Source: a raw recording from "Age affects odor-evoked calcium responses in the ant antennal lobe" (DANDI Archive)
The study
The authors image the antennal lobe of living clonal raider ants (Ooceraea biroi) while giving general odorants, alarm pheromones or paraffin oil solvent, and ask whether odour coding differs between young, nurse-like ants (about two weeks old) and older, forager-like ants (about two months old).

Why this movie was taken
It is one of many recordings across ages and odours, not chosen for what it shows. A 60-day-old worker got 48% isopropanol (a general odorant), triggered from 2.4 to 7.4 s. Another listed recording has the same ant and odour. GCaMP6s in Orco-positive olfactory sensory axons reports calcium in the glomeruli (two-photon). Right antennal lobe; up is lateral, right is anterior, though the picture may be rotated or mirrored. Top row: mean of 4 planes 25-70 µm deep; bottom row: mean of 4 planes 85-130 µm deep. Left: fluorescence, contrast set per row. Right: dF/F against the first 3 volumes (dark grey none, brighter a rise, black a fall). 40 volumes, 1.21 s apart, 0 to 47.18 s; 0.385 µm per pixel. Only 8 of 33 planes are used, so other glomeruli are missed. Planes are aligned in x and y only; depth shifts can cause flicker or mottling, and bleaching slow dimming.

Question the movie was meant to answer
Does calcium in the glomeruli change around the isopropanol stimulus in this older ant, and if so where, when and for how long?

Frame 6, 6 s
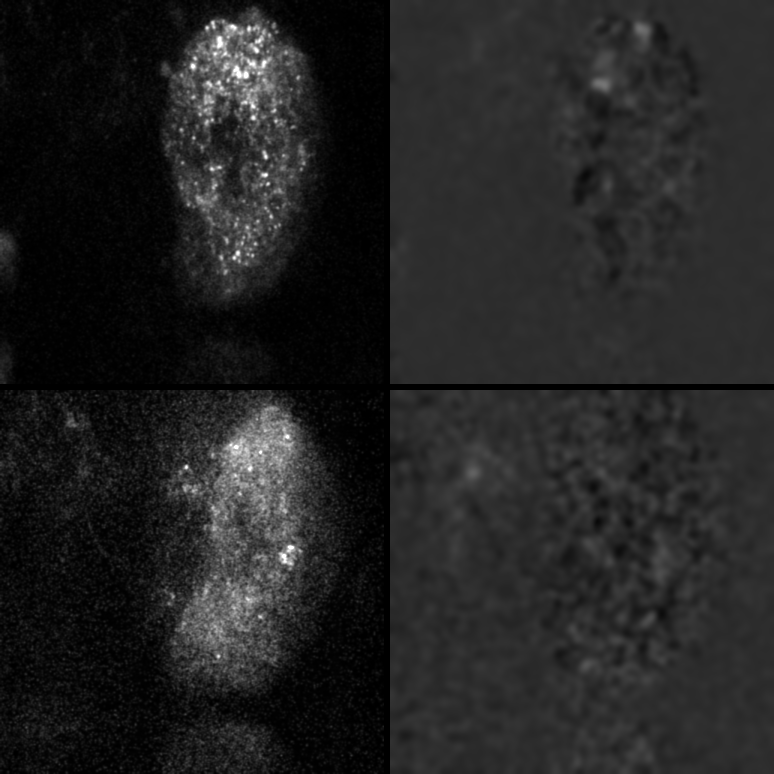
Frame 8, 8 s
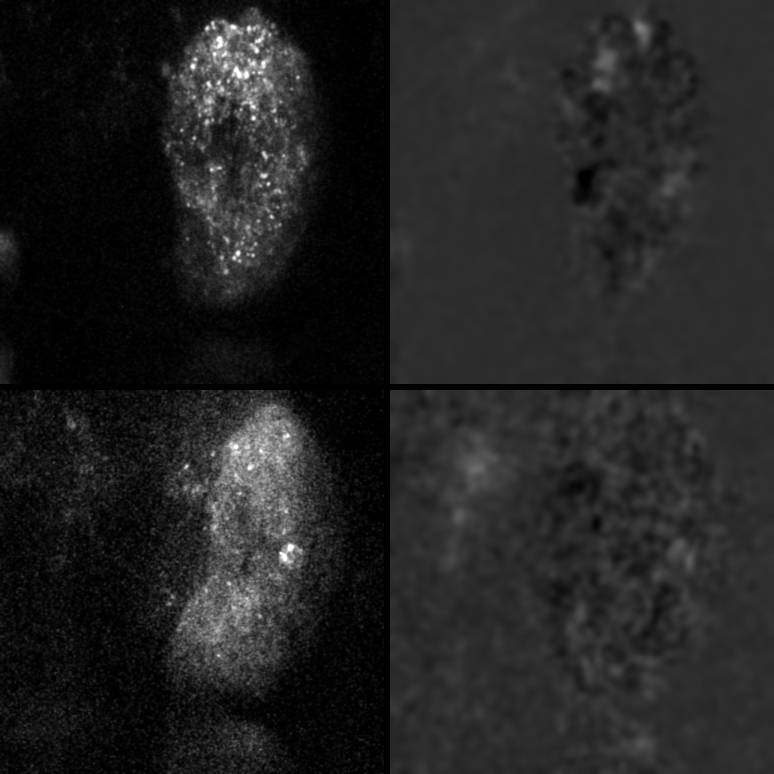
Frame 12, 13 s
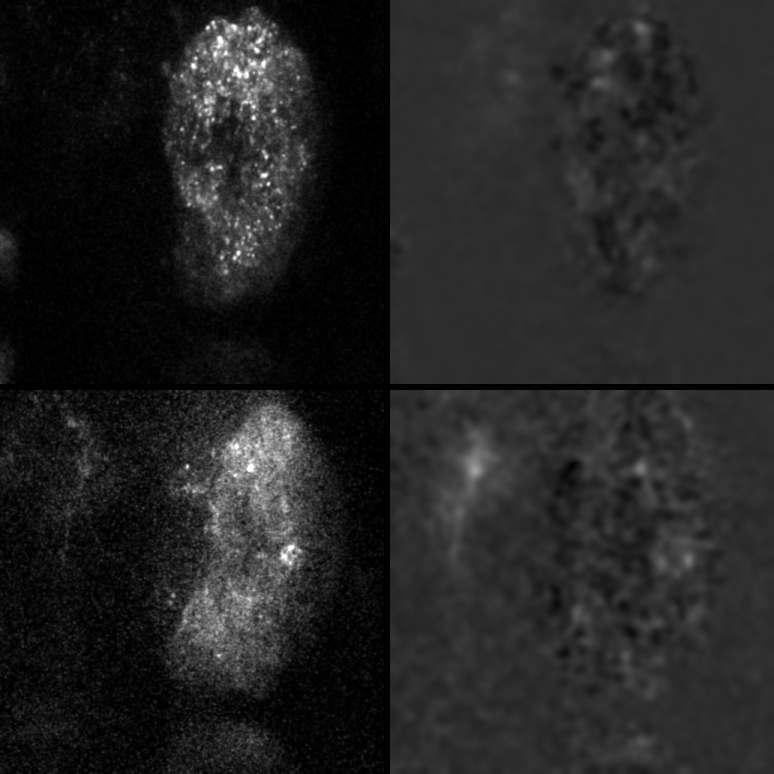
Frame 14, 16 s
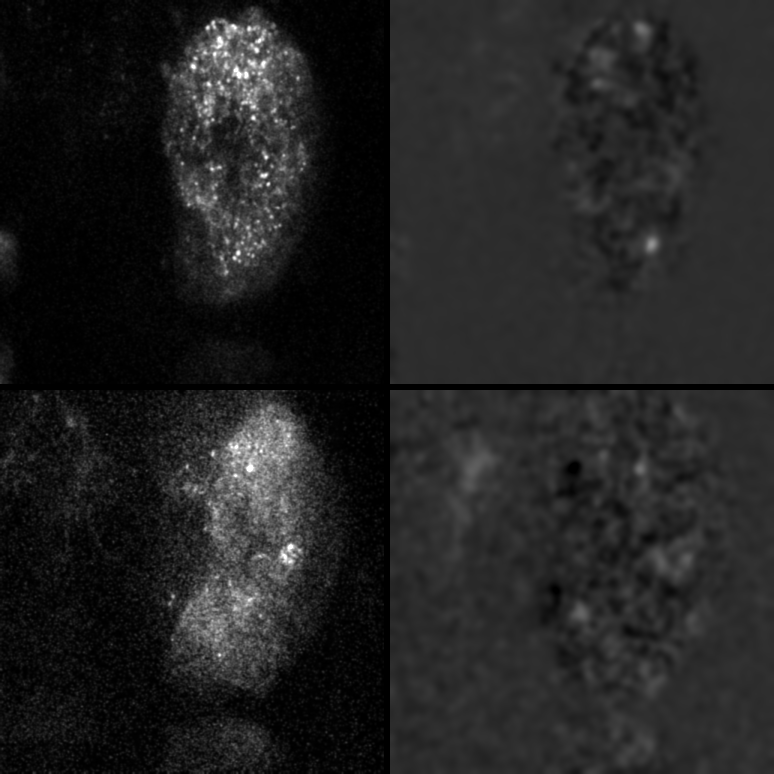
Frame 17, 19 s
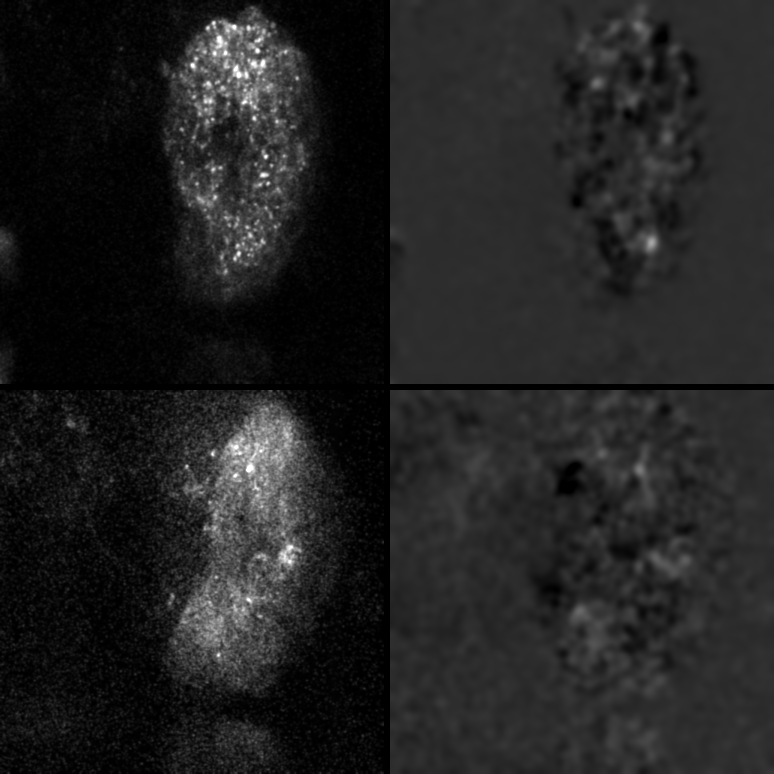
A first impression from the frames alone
A spot with a tail outside the lobe brightens after odour onset and peaks seconds after offset. Seen: a faint spot at 5 to 7 s becomes a round patch with a thin tail at 8 to 10 s, is brightest at 13 s, dims from 15 s and is nearly gone by 19 s. It is among the largest, most coherent dF/F changes in the deep row, yet lies outside the neuropil where labelled sensory axons should end. It is slower than the lateral glomerular rise. My notes record a similar process brightening after odour onset in two other recordings of this ant. Inference: it could be a labelled neuron, axon bundle or off-target cell with slow odour-linked calcium, or an autofluorescent structure such as a trachea brought into view when the ant moves. The faint return at 47 s without odour favours movement, but does not explain why it follows odour onset in other recordings.

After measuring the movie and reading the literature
A nerve-like fibre outside the smell centre flashes
In all three recordings of one ant, a branching, beaded, nerve-like fibre behind the smell centre brightens soon after an odour starts, and in one recording it does so again without odour; it may be a labelled active nerve cell, but its identity and trigger are untested.

The sensor in these ants is meant to mark the axons of smelling neurons, which end inside the antennal lobe. The first reader saw something brighten outside it. It is there. In the main movie a patch behind the lobe rises from about 25 to 75 units, beginning in the same volume as a glomerular response (4.8 s), peaking at 13.3 s and gone by about 20 s. Averaging shows a branching, beaded process about 58 µm long in projection.

In this one ant, 3 of 3 recordings show a rise from the same frame. The third, with propionic acid, is weaker and does not fully fall back. One recording adds a burst at 28 s without odour, with nearly the same map (r = 0.84).

Did it merely move into view? Three of the five rises begin without an exceptional change in the lobe's texture, and the main movie's largest shift hardly affects the spot. A neighbouring thin fibre keeps its contrast in the main movie. Other measurements go the other way. The odour onset in the second recording adjoins a real shift, and the neighbouring fibre dims there. In the main movie a cluster nearby covaries with the spot (0.53) and small local displacements are present. The top of the process does not follow the rest well.

The raw data were averaged over four planes 15 µm apart. That could turn a local depth shift into a brightening, and could merge separate fibres into one apparent arbor. The change panel also uses a baseline that was still falling. I give a static structure coming into focus about 20%. The full 33-plane stack would decide, and was not available.

In other ants a beaded process is visible by eye in 3 of 3 recordings, probably two animals, but none gives a clean repeat: one rise adjoins a shift, one does not exceed its starting level, one precedes the usual response. I therefore limit the claim to one ant.

The best reading, at about 75%, is calcium in a labelled neurite outside the glomeruli. Seen: its form, its repeats, and one clear odour-free burst. Untested: that it is a neuron, whether it is off-target or a true Orco axon, and whether odour, airflow or the ant's movement triggers it.

The nearest paper I opened reports off-target label and axons outside glomeruli in larvae of the same line, without activity. The source paper calls the expression specific and measures only the lobe. Its predecessor was not readable, so novelty is provisional.

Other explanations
1. A local depth shift brings a static labelled structure into focus (about 20%). For: shifts adjoin some onsets; neighbours covary or shift slightly; the structure is thin; planes are averaged. Against: in the main movie the largest lobe shift gives almost no spot change, and 3 of 5 rises begin without an exceptional lobe shift. A static structure would still need a repeatable local shift lasting several seconds.

2. Autofluorescent trachea or DsRed bleed-through (about 5%). Needs movement as well. Against: beaded form and repeated 2-3x rises. No wild-type control.

3. Identity, within the calcium reading: Orco-positive sensory axons outside the glomeruli, about 40%, against an off-target neuron, about 60%. For axons: this line labels larval mouthpart axons that pass through the subesophageal ganglion to the deutocerebrum. For off-target: the same line labels some Orco-negative cells in larvae. No adult staining available.

4. Trigger, within the calcium reading: movement, arousal or air switching instead of odour, about 50%. For: the odour-free burst; shifts next to some odour onsets. Against: the main onset has no exceptional lobe shift. Not tested.

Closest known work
Nearest: PMC13692247 (passages read), the Orco-promoter GCaMP6s line in O. biroi larvae. Same: off-target or leaky label in Orco-negative cells, and labelled processes outside glomeruli. Differs: larvae, anatomy only. Left as new: activity in a process outside the adult lobe, in one ant.

Others:
- PMC11917485 (passages read): Aedes orco-QF2 lines with spurious central-brain label attributed to 3xP3 markers; no activity there.
- PMC5063964 (passages read): Anopheles Orco neurons innervate the SEZ; anatomy.
- PMC10168698 (passages read): fly neuromodulatory neurons active in walking; behaviour recorded, different drivers.
- PMC13733831 (abstract only): spontaneous calcium in ant pupal OSNs.
- PMC11265976 (passages read): the source; measures the lobe only.

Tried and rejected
- Pure whole-lobe movement: not supported for the main odour event or the 28 s event; local movement stays open.
- Similarity to the first frames: discarded, because frames 1-4 contribute to their own template.
- Bright bodies near the spot as a reference: ambiguous (corr 0.22-0.24).
- Masked arbor traces in other ants: masks chosen from the same frames, so not independent. With fixed ROIs only rec_16043338 clearly rises above its start after odour, and it is confounded by a shift.
- 'Stereotyped across ants' and 'bursts as a unit': dropped. The likeness is by eye, the main/rec_16037596 image correlation is only 0.10, and the top segment follows poorly.
- 'Odour-evoked': not accepted without solvent trials.

